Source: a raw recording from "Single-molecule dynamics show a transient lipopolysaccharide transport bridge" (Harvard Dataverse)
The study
The authors film single dye-labelled subunits (LptA, B, C, D or E) of the machine that carries lipopolysaccharide (LPS) from the inner to the outer membrane, in bacteria inferred to be live Escherichia coli. Conditions include induced LptC variants, an LptC-LptA fusion and LpxC inhibition, each with controls.

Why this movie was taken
It is one of several recordings of labelled LptB (yellow to white; tag and dye unknown), the cytoplasmic ATPase of the inner-membrane complex, in cells with extra wild-type LptC induced by arabinose (concentration unknown); uninduced cells are the control. TIRF lights only the cell side next to the coverslip. Blue cell bodies come from one inverted phase-contrast still taken about 28 s earlier and repeated in every frame, so they cannot show change and may be offset. 150 frames, 0.10 s apart, 0 to 15.2 s, the start of a 51 s recording; no stimulus is recorded. Spot-rich 30.7 µm crop, 0.080 µm per pixel, smoothed, background subtracted, fixed contrast, no bleach or drift correction. Spots may vanish by bleaching, blinking or leaving the lit zone; some may be dye on the glass. Brightness and spot counts are not comparable between movies.

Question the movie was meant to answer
How do single LptB spots move or stay put in these cells when extra LptC is induced, compared with the uninduced control?

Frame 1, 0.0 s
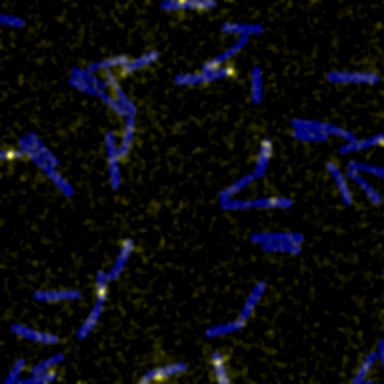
These rod-shaped bacteria, inferred to be live *E. coli*, must keep supplying lipopolysaccharide to the outer leaflet of their outer membrane. From other work, LptB dimers hydrolyse ATP on the cytoplasmic face of the inner membrane and drive LptF and LptG to extract LPS. LptC and then LptA pass it across the periplasm to LptD and LptE, which insert it at the surface. LptB rides with its membrane complex, so its motion can report the state of the machine: a complex joined through LptA to the outer membrane should be held nearly in place, whereas an unbridged one should diffuse in the inner membrane. The contrast need not be sharp, since in other work an outer-membrane receptor still roamed a patch about 0.18 µm in radius and an inner-membrane partner about 0.27 µm (PMC5147803). Extra wild-type LptC might change the balance by altering how many complexes carry LptC. Drawing LptA onto free LptC is less likely, because LptC reportedly recruits LptA only within a correctly formed inner-membrane complex (PMC8727689). The uninduced cells are needed to judge.

At this first moment only a few cells carry a compact, bright LptB signal, for example at a cell end and near a junction in a chain of cells, while many show none, as expected if few molecules are labelled and lit. Fainter, spread signal along other cells could be LptB moving during the exposure, or out-of-focus or cellular background. One frame cannot separate bridged from mobile LptB, and the earlier cell outlines make exact polar positions uncertain.

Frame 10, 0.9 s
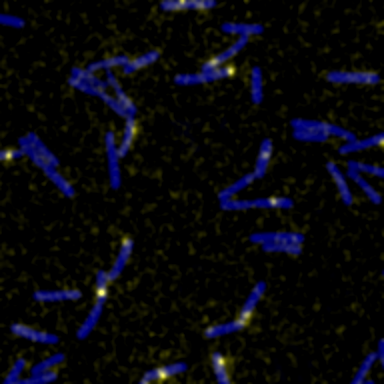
Over this first second LptB appears to be in two states. At the chain junction, at one of two touching cell tips and along the cell below the bent chain it does not move measurably. That is what a complex held through LptA to the outer membrane would do, although a stuck dye would look the same and a slow, crowded complex is hard to exclude over so short a time. At the neighbouring touching tip and at the single bright cell pole, LptB instead jitters by 0.2–0.4 µm, as a slowly diffusing or loosely confined complex would.

In the two-cell pair, LptB is dim and fixed at the joint from the start, and a second signal appears in the upper cell by about 0.3 s. The two are seen together, about 0.7 µm apart, at 0.6–0.9 s, so they are separate molecules, not one wandering complex. The upper cell of the bent chain likewise carries two signals about 0.8 µm apart from the first frames. The one at the cell end disappears by 0.8 s while the mid-cell one stays, so nothing need have travelled between them. Whether extra LptC sets this mix needs the uninduced cells.

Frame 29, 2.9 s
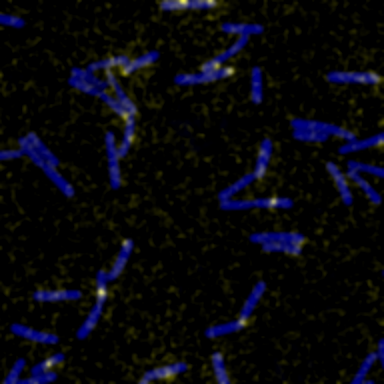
LptB keeps both behaviours over these two seconds, and the fixed molecules now look more convincing. At the chain junction, one touching tip, the joint of the two-cell pair and the cell below the bent chain, LptB has stayed put for nearly 3 s with no spreading of its position, and the last only flickers in brightness. Such immobility favours anchoring, perhaps through an LptA bridge, over slow free diffusion, though dye stuck to the glass remains possible. At the single bright cell pole LptB instead creeps outward about 0.4 µm in all and is lost by 1.9 s.

In the curved cell, LptB creeps about 0.7 µm along the cell from 0.9 to 2.3 s in small frame-to-frame steps, as a slowly diffusing membrane complex should, and then fades. Fainter signals afterwards lie apart along the cell and could be the same molecule dimmed or others arriving. The bent chain's upper and adjoining cells both carry LptB at 1.8 s, so at least two molecules are present there. Other spots vanish within a second, by bleaching or leaving the lit zone.

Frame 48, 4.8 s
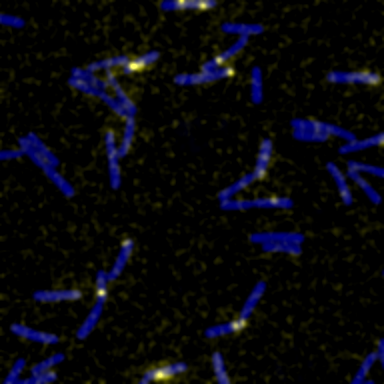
LptB stays mixed between held and moving complexes. At the chain junction, one touching tip, the two-cell joint and the cell below the bent chain it has now stayed fixed for 4.8 s. At the neighbouring touching tip LptB persists too but jitters over a few tenths of a micrometre, so the two tips differ although they share the same surroundings; a further signal appears beside them by 3.7 s and is gone by 4.8 s. The fixed ones fit bridged complexes, with stuck dye still possible.

In the curved chain, LptB brightens, creeps about 0.4 µm along the cell from 3.0 to 4.0 s and is lost by 4.2 s without any faster run, so bleaching or blinking is likelier than sudden release. In the upper left cell, LptB creeps about 1 µm from 2.9 to 4.5 s in steps of about 0.1 µm, which is the clearest slow diffusion so far and suggests an unbridged complex.

In the two-cell pair a signal comes and goes at the far end while the joint keeps its own, about 2.3 µm away, so these are different molecules. Changes of about 2 µm within a fraction of a second in the bent chain are also too fast for a large membrane complex.

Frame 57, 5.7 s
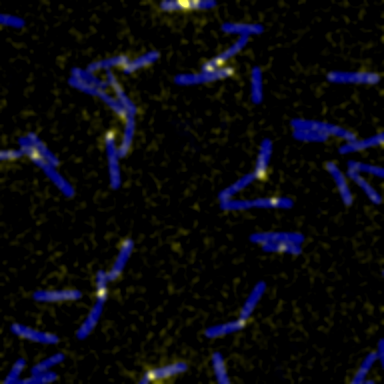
LptB held at several sites outlasts this interval. It remains fixed at the chain junction, the two-cell joint and below the bent chain for 5.7 s, the last only flickering. At the touching tip, LptB nearly disappears at 5.1 s and is back in place by 5.2 s, so blinking is likelier than unbinding and recapture. LptB also brightens from 5.3 s at the bent chain's joint but shifts there by a few tenths of a micrometre. The strictly fixed signals suit complexes tethered through LptA, although stuck dye would look the same.

In the upper left cell, a second LptB lights up from 5.0 s about 0.8 µm from the one that had crept there, and the first drifts back by about 0.5 µm as both fade by 5.7 s. Movement back and forth along the cell is what undirected diffusion predicts. The two-cell pair likewise shows joint and far-end signals together at 5.4 s, confirming different molecules.

New LptB signals appear in the left-hand clusters from 5.1–5.3 s, one persisting to 5.7 s. Diffusing complexes may have slowed or been captured, but recovery from blinking or entry into the lit zone would look alike.

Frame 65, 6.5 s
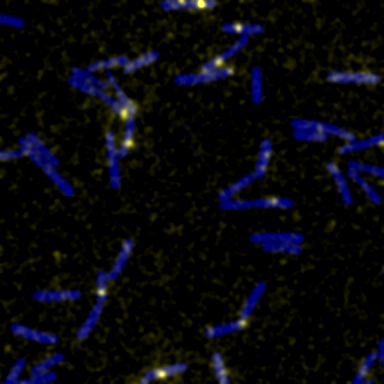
LptB again separates into fixed and slowly moving molecules. At the chain junction, one touching tip, the two-cell joint and below the bent chain it has been fixed for 6.5 s, apart from the tip's one dark frame; these are the best candidates for complexes bridged through LptA, though stuck dye is not excluded. At the far end of the junction's chain, LptB that had also stayed in place since the start is lost at about 6.5 s without moving away, as bleaching or blinking would do.

The new signals are mobile. In the left-hand cluster, LptB slides about 0.6 µm between 5.9 and 6.3 s and dims as it goes, so this loss could be a diffusing complex leaving the lit zone as well as bleaching. In the neighbouring cluster, LptB brightens by 6.0 s at the curved chain's upper bend and wanders 0.2–0.3 µm, and a second appears at the lower bend and shifts 0.3–0.6 µm.

In the bottom cell, one LptB signal dims from 5.9 s but stays faintly where it was until 6.3 s, while another brightens about 0.8 µm away from 6.1 s. Both are visible together, so a different molecule lights up there and no complex needs to have run down the cell. At the bent chain's joint, LptB fades by 6.1 s as fainter signal appears in the upper cell, which is ambiguous.

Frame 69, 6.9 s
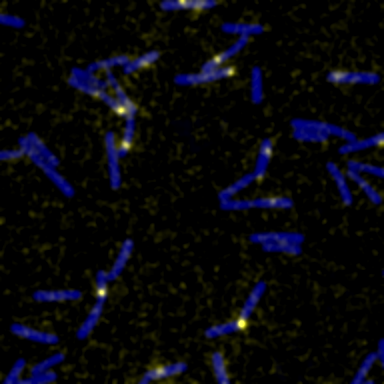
LptB is fixed at some sites and drifts slowly at others. At the chain junction it has not moved for 6.9 s. At the joint of the two-cell pair LptB has likewise kept one position since the start, dim until now, and brightens about two- to threefold from 6.8 s without any shift. One fixed molecule was probably joined by a second lighting up at almost the same point, although brightening of a single dye is possible. In the upper-left cluster, two LptB signals near the ends of neighbouring cells each shift about 0.3 µm. That is several times the position scatter of the fixed molecules, so it is probably real, slow movement in a crowded membrane. It is too far for slack in a bridge that spans a periplasm tens of nanometres wide.

Losses again leave no visible track: the LptB signal in the uppermost T-shaped pair fades between 6.5 and 6.7 s, so bleaching or blinking is likelier than release. The bottom cell's newer signal creeps about 0.3 µm and dims from 6.7 s, as a diffusing complex would. In the right-hand single cell, signal spread along the cell becomes concentrated toward one end from 6.6 s. A mobile complex may have slowed there, but a different molecule would look the same.

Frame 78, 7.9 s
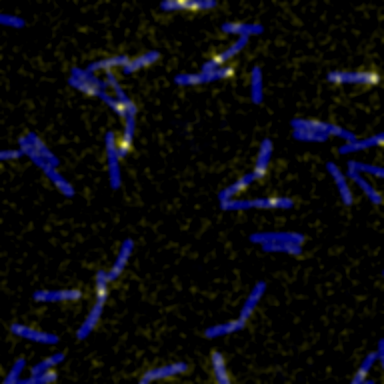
LptB is lost without movement at one of its fixed sites. At the joint of the two-cell pair, LptB stays bright and in place until 7.4 s, drops in one step to its earlier dim level by 7.6 s, and the dim signal is itself gone by 7.9 s, with no track leading away. Two molecules that shared the site probably bleached or blinked in turn, which is likelier than release into the membrane.

In the right-hand single cell, LptB is compact near one end at 7.1 s, lies toward both ends at 7.3 s, then stays at the opposite end from 7.5 s. The gap is over 2 µm, so at least two molecules are present, and my suggestion of one mobile complex slowing there now looks weak.

LptB at the chain junction and below the bent chain has now stayed fixed for 7.9 s, and one touching tip also keeps its own. The upper-left pair keeps drifting by about 0.3 µm, and its displacement still grows with time instead of levelling off, so slow diffusion is a better reading for it than anchoring.

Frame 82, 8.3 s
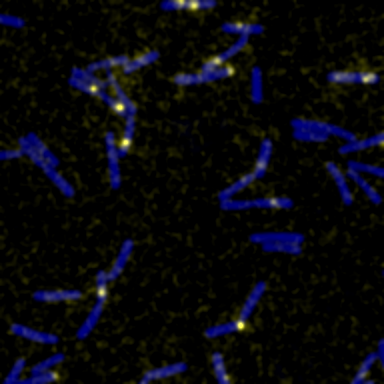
A new LptB signal appears beside the joint of the two-cell pair, where a fixed one had just been lost. It is faint at 7.8–8.0 s and bright and compact by 8.3 s, but it lies 0.3–0.5 µm from the former site and shifts between frames, whereas the earlier signal had kept its place to about 50 nm. A second, mobile complex lighting up or arriving is therefore likelier than the first dye recovering from a blink.

In the upper-left cluster, the spread LptB signal becomes compact by 8.1 s and is sharp at 8.3 s, probably as local motion slows or the molecule comes into better focus. Its neighbours persist but continue to drift by a few tenths of a micrometre, more like slow diffusion than a firm tether.

In the right-hand single cell, LptB sits at one end until 8.2 s, then lies about 0.4–0.5 µm inward, possibly an unbridged complex or a second molecule. LptB at the chain junction, below the bent chain and at one touching tip remains fixed, now for 8.3 s.

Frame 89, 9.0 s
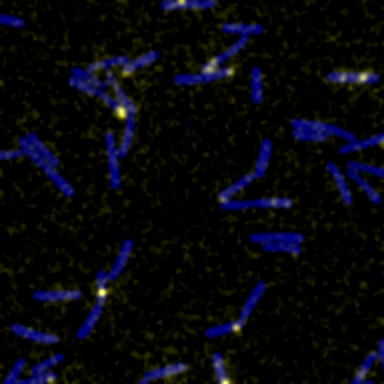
LptB is lost at two sites in the upper-left group while a neighbour persists. In the curved cell it is bright until 8.4 s, dims at 8.5 s and is gone by 8.6 s. In a neighbouring cell it fades in place by 8.8 s. Neither leaves a visible track, so bleaching or blinking is likelier than release. The third signal in this group persists but becomes elongated and shifts about 0.4 µm at 9.0 s. Two molecules may overlap there, or one complex may have moved; an LptA tether alone would not allow so large a shift.

In the bent chain, LptB lies in the middle cell at 8.7–8.9 s and a second signal appears at the lower joint at 8.9 s while the first is still visible. These are separate molecules, not one complex running along the chain. The right-hand cell again carries two at once.

LptB beside the two-cell joint dims and moves back and forth by 0.3–0.5 µm, as a slowly diffusing complex would. The chain junction has held its LptB without movement for 9.0 s, still consistent with an LptA bridge or stuck dye.

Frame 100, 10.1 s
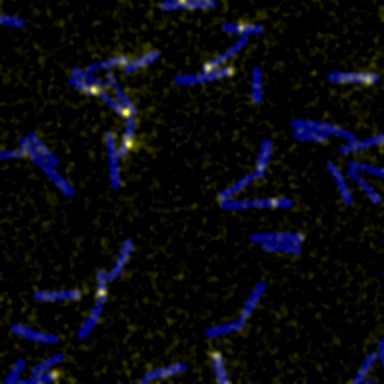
LptB reappears as compact signal in the upper-left group, where two signals had recently been lost. In the curved cell it appears by 9.6 s and then drifts about 0.4 µm by 10.0 s. In the neighbouring cell it emerges faintly by 9.6 s and shifts about 0.4 µm before settling and brightening. These molecules move, so their positions cannot show whether the old ones recovered from blinking, re-entered the lit zone or were replaced. The third signal shifts about 0.4 µm over the interval, consistent with slow diffusion.

Beside the two-cell joint, LptB brightens at 9.6 s, dims by 9.9 s and is gone by 10.1 s, having roamed about half a micrometre while lit. In the bottom cell it vanishes from one end by 9.2 s and appears about 2 µm away at 10.1 s, probably as another molecule.

LptB below the bent chain and at the chain junction stays fixed, with only frame-to-frame flicker, now for 10.1 s. An LptA bridge and stuck dye both remain possible.

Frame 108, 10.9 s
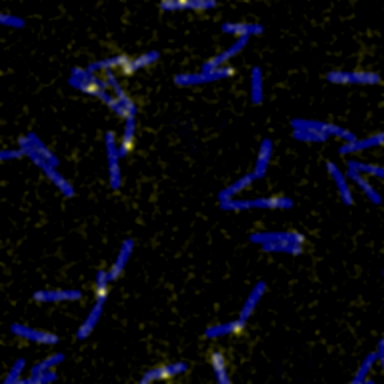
LptB in the upper-left group is lost at one site while two neighbours persist, so these complexes behave independently. At the upper bend of the curved chain, LptB is bright until 10.2 s, then falls to a faint, spread signal by 10.4–10.5 s. Bleaching or blinking is likelier, though release into fast diffusion, blurred within one exposure, is possible. Lower in that chain, LptB dims at 10.5 s and recovers by 10.8 s while drifting about 0.3 µm, which suggests blinking of a slowly moving complex. Above them, LptB appears where two cell ends meet by 10.4–10.5 s and stays nearby, perhaps newly arrived, though no approach is visible.

Another LptB lights up near the two-cell joint by 10.8–10.9 s. It lies about 0.7 µm from the site that was fixed for the first 7.8 s, so it is probably another molecule and says nothing about whether the first had bleached. The chain junction has held its LptB for 10.9 s. One of the touching tips, the one that had been jittering, loses its LptB by 10.4 s while the other keeps its fixed one, and LptB below the bent chain remains fixed. LptA bridging and stuck dye both remain possible.

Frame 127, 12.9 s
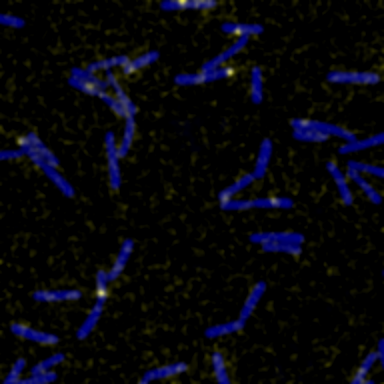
LptB at the chain junction goes dark for about 0.3 s, at 12.3–12.5 s, and returns at nearly its former brightness to within about 25 nm of its former position. Blinking of one held molecule explains this far better than unbinding and replacement, and the abrupt loss and full recovery suit a single dye. This strengthens the case that one molecule has been held there throughout, although the dark gap itself cannot be checked. Below the bent chain LptB stays fixed. Both fit an LptA bridge, and stuck dye still does too.

In the curved chain, LptB brightens at the upper bend by 11.2 s, wanders 0.2–0.3 µm until 12.6 s and is gone by 12.9 s without a visible track; a fainter signal at the lower bend shows from about 11.9 to 12.5 s. Above, LptB is compact where two cell ends meet at 11.2 s, and from 11.3 s a second signal lies about 2 µm away at the far end of one cell. Both are visible together, so they are different molecules.

Near the two-cell joint, LptB at its more recent position dims, recovers by about 12.1 s and is lost by 12.9 s, so whether bleaching or blinking ended it is unclear.

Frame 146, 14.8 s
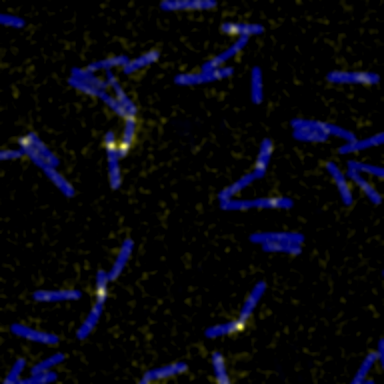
LptB lights up again at new places without a visible approach. In the lowest cell of the curved chain it appears near both ends by 13.9 s. The signal at the lower end brightens and holds until 14.5 s, then shifts about 0.3 µm by 14.8 s, which is more than the fixed molecules ever move and so suggests slow diffusion. A second LptB then lies about 1 µm away over the neighbouring cell. With the first still present, it must be a separate molecule, newly lit or arrived.

LptB also appears near the two-cell joint, faintly at 13.9 s and brightly from 14.2 s. It wanders and lies a few tenths of a micrometre from the original fixed site, so another molecule is likelier than the first returning. Below the T-shaped pair, the touching tip keeps its LptB fixed to about 30 nm until 14.2 s, then loses it in one frame and stays dark to 14.8 s. A single abrupt loss after so long without movement favours bleaching of one dye over release.

The chain junction and the cell below the bent chain keep LptB in place, still compatible with bridging or stuck dye.

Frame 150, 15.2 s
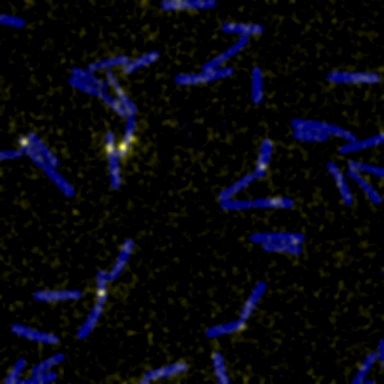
LptB ends this stretch still divided between fixed, slowly shifting and briefly lit molecules. In the lowest cell of the curved chain, LptB at the lower end and its neighbour about 1 µm away both persist. LptB brightens at the upper end at 14.9 s and fades, while another signal appears mid-cell from 15.0 s. Both are faintly visible then, so separate molecules are likelier than one complex running down the cell.

The bent chain's upper cell carries two LptB signals about 1.6 µm apart: one near the joint throughout, and one at the free end that is bright from 14.9 to 15.1 s and gone at 15.2 s. What could look like a jump is one molecule going dark while the other remains.

LptB near the two-cell joint dims sharply by 14.9 s and is faint by 15.2 s. In the uppermost T-shaped pair it is bright at 15.0 s and fades in place by 15.1 s. Both favour bleaching or blinking over release. LptB at the chain junction and below the bent chain stays fixed, so anchoring, perhaps by LptA, is the better-supported reading for those molecules, while many others here move. Whether extra LptC changes the balance requires the uninduced cells.

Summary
From other work, LptB dimers power LPS extraction at the inner membrane. An LptC–LptA bridge to LptDE should hold the complex nearly in place, and an unbridged complex should diffuse. Here compact LptB signals fall into two groups, with fainter, spread signal in other cells that may be fast complexes blurred during exposure.

A few are fixed to about 25–55 nm, roughly the precision of the measurement, and their displacement does not grow over 3 s: the chain junction and the cell below the bent chain from 0 to 15.2 s, one touching tip until 14.2 s, the two-cell joint until 7.8 s and the far end of the junction's chain until about 6.5 s. The junction went dark at 12.3–12.5 s and returned within about 25 nm, as one blinking molecule would.

Most others drift a few tenths of a micrometre while lit, and their displacement grows with time, at roughly 0.04 µm²/s on average. Most losses left no track, so blinking or bleaching is likelier than release. Most of the apparent 1–2 µm jumps were two molecules lit together. Lasting immobility may be LptA bridging, but neither bridging nor LPS transport was seen directly.

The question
With extra LptC induced, some LptB spots stay put for many seconds (junction and cell below the bent chain at 0.0, 5.7, 7.9, 10.9 and 15.2 s) and more move slowly. Stuck dye could explain some fixed spots, although all of them here lie over cells, which cover only about a tenth of the field. The clearest movement is in the upper left cell, where LptB creeps about 1 µm between 2.9 and 4.5 s, and in the curved cell, where it creeps about 0.7 µm between 0.9 and 2.3 s. In the bottom cell at 5.8–6.3 s two molecules are visible together, so no run is shown there.

Uninduced recordings from the same set show the same two groups. Among compact spots lasting at least a second, the share of tracked time spent fixed was about 0.4, 0.4 and 0.7 in three induced recordings and 0.5 in each of two uninduced ones, with no consistent difference. This does not rule out an effect: there are few recordings, some fixed spots in the other recordings, induced and uninduced, lay off the cells, and fast, blurred molecules are missed.

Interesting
1. At the two-cell joint, LptB was fixed for 7.8 s, and a second molecule probably lit up at almost the same point from 6.8 to 7.5 s. Later signals (8.3, 10.9, 12.1 and 14.2 s) lay 0.3–0.7 µm away and moved, so they were probably other molecules and not returns to a capture site. Tracking LptB with LptD together would test whether the fixed site marks an LptDE partner.

2. Most of the fixed signals lay at cell ends or joints, perhaps because bridges gather at poles or division sites. I have low confidence, because there are only five, the outlines may be offset, TIRF lighting is uneven, and the signal below the bent chain lies away from the cell ends. Mapping many tracks onto simultaneous membrane or septal labelling would test it.

3. Two touching tips behaved differently: LptB at one was fixed to about 30 nm, while 0.7–1.6 µm away its neighbour roamed and its displacement levelled off at a few tenths of a micrometre. A periplasm tens of nanometres wide allows no such slack in a bridge. The roaming one may be moving with an outer-membrane partner or be an unbridged complex in a membrane patch; other work finds patches about 0.18 µm in radius for an outer-membrane receptor and 0.27 µm for an inner-membrane protein (PMC5147803). I have moderate confidence that the difference is real and low confidence in its cause. Two-colour tracking of LptB with LptD, with fixed cells as an error control, would test it.

